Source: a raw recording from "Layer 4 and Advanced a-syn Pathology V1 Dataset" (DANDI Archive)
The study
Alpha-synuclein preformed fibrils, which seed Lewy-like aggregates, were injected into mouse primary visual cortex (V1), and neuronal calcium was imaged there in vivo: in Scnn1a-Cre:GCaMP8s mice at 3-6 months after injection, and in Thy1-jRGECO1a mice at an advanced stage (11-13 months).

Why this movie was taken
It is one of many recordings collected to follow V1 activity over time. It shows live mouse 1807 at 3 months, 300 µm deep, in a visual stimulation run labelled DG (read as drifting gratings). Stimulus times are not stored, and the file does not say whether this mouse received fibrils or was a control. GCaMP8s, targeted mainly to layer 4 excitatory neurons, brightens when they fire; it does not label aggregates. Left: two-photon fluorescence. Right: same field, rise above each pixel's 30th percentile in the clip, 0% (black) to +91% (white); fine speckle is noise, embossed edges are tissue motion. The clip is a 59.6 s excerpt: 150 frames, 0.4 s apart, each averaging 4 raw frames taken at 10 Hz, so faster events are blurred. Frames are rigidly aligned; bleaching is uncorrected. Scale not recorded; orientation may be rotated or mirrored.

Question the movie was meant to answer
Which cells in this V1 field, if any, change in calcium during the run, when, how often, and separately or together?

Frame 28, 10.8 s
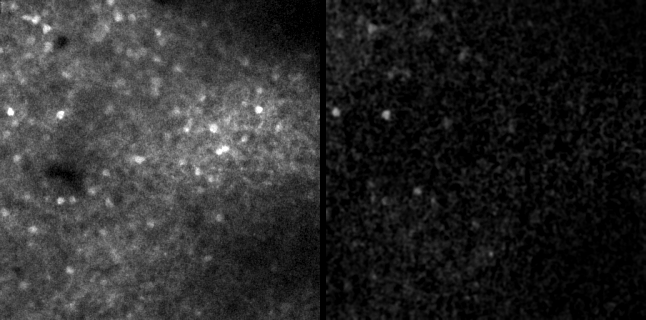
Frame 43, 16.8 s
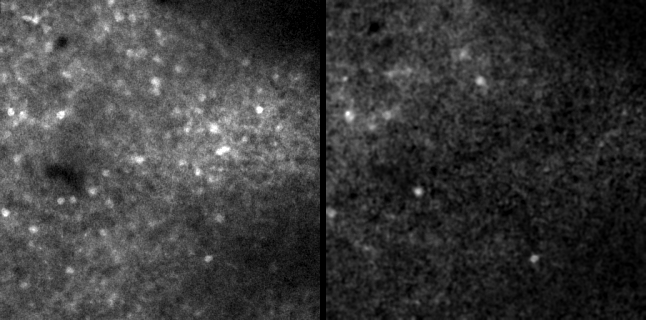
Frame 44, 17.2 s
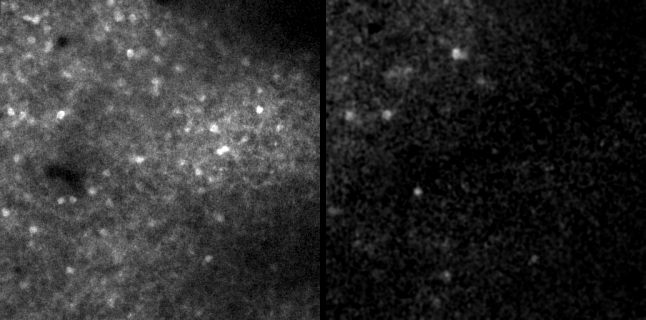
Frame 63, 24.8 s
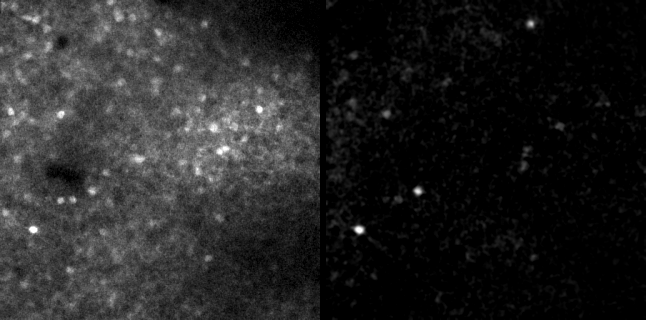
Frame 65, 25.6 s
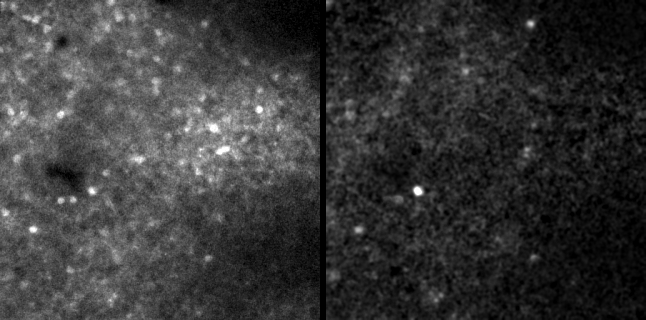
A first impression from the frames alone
Nearly the same set of cells returns about 3.6 s later. The close-ups at 16.8-17.2 s and 20.4 s show almost the same constellation of raised cells, while at 18.4 s most are faint or absent. The notes treat these cells mostly one by one. Inference: a local assembly may be reactivated by a repeated stimulus phase or by recurrent excitation, which layer 4 is known to have. Haze is high at 16.8 and 20.4 s and may reveal cells that were weakly active throughout, since a few remain faint at 18.4 and 22.0 s.

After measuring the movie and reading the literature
Overlapping V1 cells brighten twice, three seconds apart
Sixteen of 165 detected cells in a mouse visual cortex field brightened together, faded, and brightened again about 3 seconds later, but repeats like this occur elsewhere in the same clip and in four of five other movies, and their cause could not be tested because stimulus times and behaviour are not stored.

The decisive tests, locking to grating onset, direction or behaviour, cannot be run: none of these is stored. So the cause is untested.

What is seen: in this field of visual cortex, 16 of 165 cells, many in the upper left, brighten near 16.8-17.6 s, fade by more than half, and brighten again near 19.6-20.8 s. Nineteen cells are shared between the volleys, where about seven are expected from equally active cells. Haze rises with both volleys, but regressing each cell's surroundings out leaves the result. Motion is under half a pixel.

What speaks against a special event: a count of 16 is no more than the best chance coincidence expected somewhere in a clip (95th percentile 16 in a check), and similar counts occur at frames 114-128. A correlation measure is exceeded by 8% of window pairs. The sets overlap but differ, with 9 cells only in the first volley and 20 only in the second. The group interval is 2.8 s rather than 3.6 s. Four of five other movies contain repeats of the same kind above chance; the sparse 480 um movie does not.

A separate regularity: similarity between population patterns ripples at 4.0 s. It beats a surrogate scan over periods in 4 of 6 movies from three mice, the main one included, and fails in mouse 1159 and in the 480 um plane. I infer a 4 s stimulus cycle. The 16 cells share a phase on that cycle with the event held out (R=0.51, p about 0.016), which favours shared stimulus drive. Against this, the 2.8 s interval falls short of a cycle, the early held-out part of the clip prefers 5.8 s, and pooled onsets in this movie show no 4 s rhythm. Gratings scaled by brain state is my best account (about 60%); brain state alone is the main rival. Recurrent reactivation is not excluded, with nothing in its favour.

Could processing produce it? Four-frame averaging blurs onsets by up to 0.4 s and the excerpt holds 60 of 150 s, limiting repeats; neither would create separate volleys in compact cells. High-frequency power shows no 10-frame rhythm in the main movie, though it does in two others. Dark pixels also carry 4 s modulation in several movies, but it grows with brightness, unlike a uniform light leak.

Nearest work opened: recurring V1 ensembles during gratings and rest (PMC8376248); fibril-related synchrony in somatosensory cortex during whisking (PMC8643497). Injection status is unknown, so no disease claim is made. The record does not mention this, and no paper was found.

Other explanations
1) State fluctuation alone (arousal, locomotion), about 25%. For: haze rises across the field with both volleys; off-cycle 2.8 s interval; the group is nearly silent from about frame 103 to 142; such repeats are common across movies. Against: different cells join each volley; overlap exceeds rate-matched expectation. No behaviour recorded. 
2) Residual out-of-focus haze as main cause, about 10%. For: weaker cells peak at frames 43 and 50 with the haze. Against: ring regression leaves 16 cells, and compact somata remain in difference images. 
3) Reactivated recurrent assembly, about 3%: not excluded, no evidence separating it from common input. 
4) Motion, codec or light leak, about 2%. Shift at most 0.45 px. High-frequency power at the 10-frame rhythm is 0.9 in the main movie but 12.3 and 6.8 in two others, mostly without harmonics. The darkest 5% of pixels carry 0.25 Hz power in several movies; its amplitude rises with brightness, unlike a uniform added leak, though a small leak is not excluded.

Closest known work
PMC8376248 (opened at passages), the nearest: awake mouse V1, two-photon, 2 s drifting gratings repeated 50 times; frame-to-frame Jaccard similarity reveals ensembles recurring in spontaneous and evoked activity above shuffles. Same: overlapping cell sets recurring in a visual run. Differs: layer 2/3, GCaMP6, known stimulus times, no fibrils, many repeats. Left as new: only that a comparable short-interval recurrence is seen in this layer-4-targeted dataset. 
PMC8643497 (opened at passages): nine months after striatal fibril injection, layer 2/3 somatosensory cells have raised pairwise correlation during whisking, not in stationary epochs. Same: cortical calcium synchrony in a fibril model. Differs: area, layer, stage, injection site, and no test of a recurring set. 
PMC11015011 (not opened; abstract): V1 ensembles activated or inactivated by visual stimuli.

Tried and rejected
Exact return of the constellation: rejected, 9 cells only in the first volley and 20 only in the second. 
Haze as whole explanation: rejected by regression. 
A fixed 3.6 s recurrence: no peak at 3.6 s; best period 4.0 s. 
A unique or scan-significant event: rejected. 
My first statement that 4.0 s holds in five of six movies: narrowed, since only 4 of 6 beat the surrogate scan. 
12-direction sequence from the main movie's 48 s peak: rejected, other movies peak at other lags. 
Shared stimulus start across files: not supported. 
Codec keyframe rhythm: no support in the main movie.

